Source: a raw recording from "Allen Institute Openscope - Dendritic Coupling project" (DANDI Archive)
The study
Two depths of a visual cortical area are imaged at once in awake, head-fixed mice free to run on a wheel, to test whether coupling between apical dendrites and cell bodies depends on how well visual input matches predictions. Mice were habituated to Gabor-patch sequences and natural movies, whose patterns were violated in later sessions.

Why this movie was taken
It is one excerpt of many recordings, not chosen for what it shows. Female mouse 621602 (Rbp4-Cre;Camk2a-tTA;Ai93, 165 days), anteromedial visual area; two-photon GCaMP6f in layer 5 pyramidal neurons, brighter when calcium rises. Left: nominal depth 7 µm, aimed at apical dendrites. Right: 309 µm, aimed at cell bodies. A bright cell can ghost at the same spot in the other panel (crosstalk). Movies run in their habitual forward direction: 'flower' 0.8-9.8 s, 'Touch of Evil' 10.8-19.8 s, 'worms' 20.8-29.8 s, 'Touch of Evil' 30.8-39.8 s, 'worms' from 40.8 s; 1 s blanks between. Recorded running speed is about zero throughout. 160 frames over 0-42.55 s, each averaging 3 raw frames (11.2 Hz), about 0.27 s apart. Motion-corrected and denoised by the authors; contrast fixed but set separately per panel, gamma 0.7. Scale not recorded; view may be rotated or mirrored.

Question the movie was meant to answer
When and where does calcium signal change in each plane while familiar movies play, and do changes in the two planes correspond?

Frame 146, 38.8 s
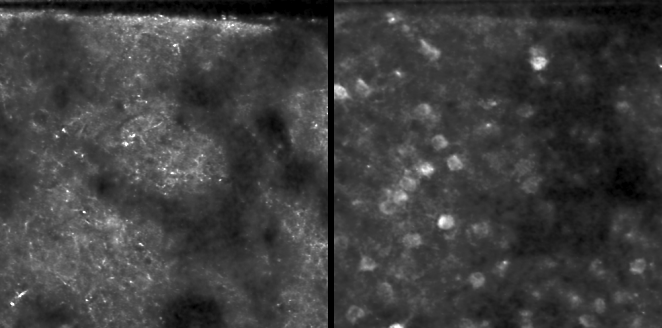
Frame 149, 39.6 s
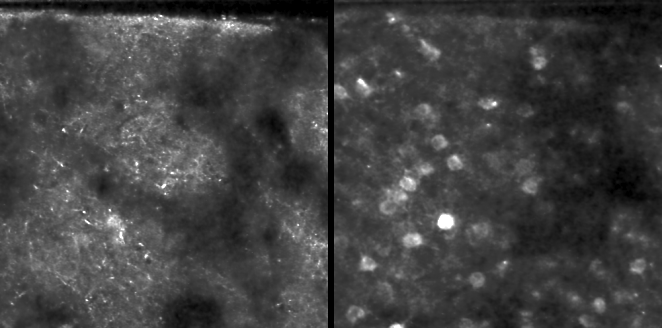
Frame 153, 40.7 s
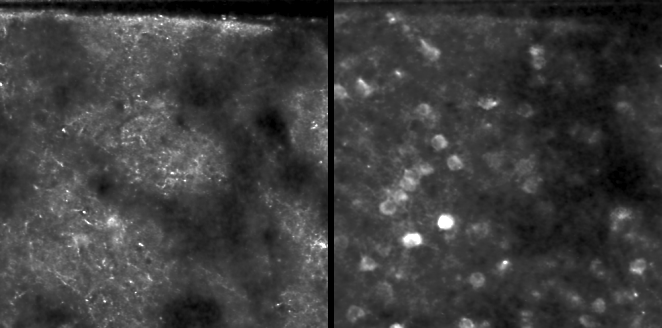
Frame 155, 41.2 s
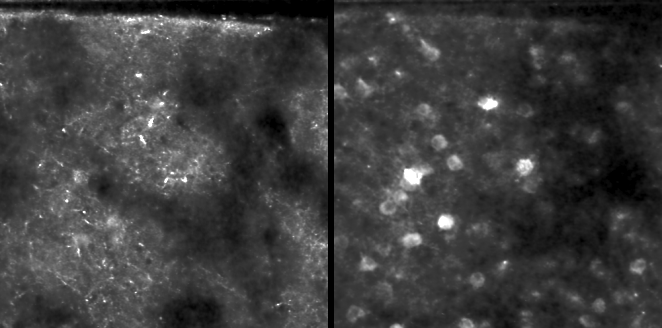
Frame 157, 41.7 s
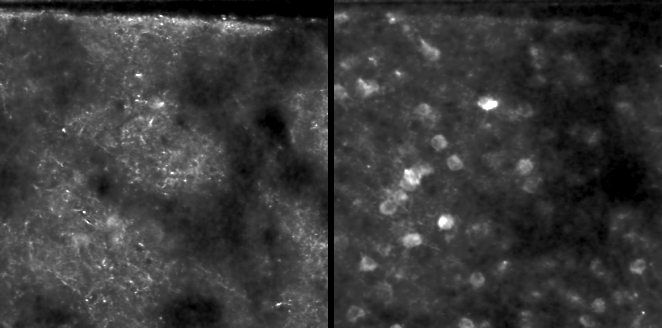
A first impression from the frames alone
The late activity comes as packets a little over a second apart, each led by different cells. Seen: tuft flares group at about 38.5-38.8, 39.6-39.9, 40.9-41.2 and 42.0-42.5 s, with different leading somata in each packet. The sequence crosses a movie end, a blank and a movie start without an obvious break in pace. Inference: an internally generated slow rhythm in a still animal could gate which ensemble fires, instead of movie content. Four packets are few, and the spacing was judged by eye, so chance grouping is quite possible.

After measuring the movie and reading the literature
Dendrite flares clump; cell bodies show no beat
In one burst of activity near the end of this recording, dendrite flares fall into four clumps a little over a second apart, but the cell bodies imaged at the same time show no such beat, and a handful of shared sources, each lighting several dendrite spots at once, would be enough to make the clumps.

The tests that would decide the rhythm, full-session 11 Hz data with pupil, face or field potential, cannot be run here. What follows concerns four packets in one bout of one movie.

The last five seconds hold the clip's largest bout in both planes. In the tuft plane the reader's packets are real as pixels: onsets peak at 38.54, 39.6-39.9, 40.94 and 42.01 s, more grouped than independent events would be (p=0.0005), also after removing ten possible crosstalk spots. Leaders mostly differ, but one soma and its tuft spots lead both packets 2 and 4.

The cell-body plane does not share the beat. Its 36 events give p=0.37, and tuft events thinned to the same number almost never look so unpaced (0.4%). Cell-body packets with 0.25 s spread would have been found about 70% of the time; looser ones would not. Somata do show some excess synchrony (p=0.03).

Clumped flares need no clock if one source lights several spots. Twelve independent firing times reach this grouping 41% of the time, and twenty 13%. One firing layer 5 neuron lights much of its tuft (PMC6974354). Here that is shown for 1 of 8 tuft groups: four spots flare with one soma all three times. The other 7 groups fired together only once. In 4 of those, members had flared alone earlier, which speaks against a single neuron, though dense labelling can mix branches in one spot. Those groups may be small synchronous sets of cells. My first argument, that three groups dominate each packet, was partly circular: scrambled timing gives 70-77% against 78-93% observed.

Even spacing of four packets arises by chance about 9% of the time. None of five other movies shows the beat over the clip, by a weak test. Soma events in single 5 s windows were grouped more often than chance (13 of 43), probably single bursts, untested. Movie locking is not detected, without a positive control; one soma fires about 1 s after both 'worms' starts, but also at 39.8 s.

Averaging to 0.27 s does not create the grouping, but it can make near-simultaneous onsets look simultaneous. The authors' denoising could smooth events; I could not test it. The 42 s excerpt ends mid-bout, so no fifth packet could be checked. Both planes' brightness co-varies (r=0.984), so state, blood or axial movement may accompany the bout.

Conclusion: tuft clumping seen; slow internal rhythm not supported; what triggers and groups the events is untested.

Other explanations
1. Genuine short internal rhythm gating ensembles, about 8%. For: 4 tuft packets, p=0.0005 against independent events, pace continues across movie end, blank and start. Against: 0 of 1 soma plane shows it; 9% chance of such even spacing; 0 of 5 other movies (low power). Spread above 0.3 s in somata would escape. 
2. Irregular small synchronous ensembles: part (b) above, about 35%. For: soma variance p=0.03; packet 3 raises somata (103,155), (175,79), (166,190) in the same frames. 
3. Locking to movie content or edges, about 8%. For: soma (239,78) fires about 1 s after both 'worms' starts (2 of 2), and packet 3 begins near 40.8 s. Against: that soma also fires at 39.6-39.9 s; same-movie similarity is no higher than different-movie (main -0.006 tuft, 0.033 soma); 'worms' start match -0.05 and -0.02. No positive control, so weak locking is untested. 
4. Motion, focus or display as sole cause, about 4%. Against: lateral shift at most 0.25 px, discrete cells flare. For a contribution: both planes' mean brightness moves together (r=0.984), and mean frame change rises near 41.5 s. Axial motion, blood and state were not tested.

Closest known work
Nearest opened: PMC6974354 (keyword passages). Widespread, highly correlated calcium events across the apical tuft of single V1 layer 5 neurons, coupled to soma, in dark and visual stimulation, still and running. Same: 1 of 8 tuft groups here behaves this way. Differs: V1, sparse labelling, no population packets. Left as new: only the four-clump timing in AM tufts, seen once. 
PMC8376248 (opened, passages): co-active ensembles in awake mouse visual cortex. Same: co-active groups. Differs: layer 2/3, no one-second pacing in what I read. 
PMC6476345 (opened, passages): alternating field-potential components in slow rat cortical states. Differs: rats, field potential. 
PMC10860604 (opened, passages): methods for dendrite and soma ROIs only. 
PMC5444901 (not opened, abstract): up/down transitions in quiet wakefulness, relevant to rival 1.

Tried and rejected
Shift test on somata as main evidence: too weak. Claim that packets are "mostly branches of the same cells": withdrawn as general after the recurrence check gave 1 of 8 groups and the share null showed circularity. Averaging as cause: binning random times at 0.27 s leaves the 95% limit unchanged (0.283 to 0.279 for 70 events). 5 s windows: merged units 2 of 43 below 0.05, as chance predicts; soma ROIs about 13 of 43, more than chance and three of them in main; I infer single synchronous bursts raise the statistic, but did not test that. Movie-locking by repeats: nothing, no positive control; first script stopped on a length error and was rerun differently. Cannot be run here: raw 11 Hz, full session, pupil, face, field potential.

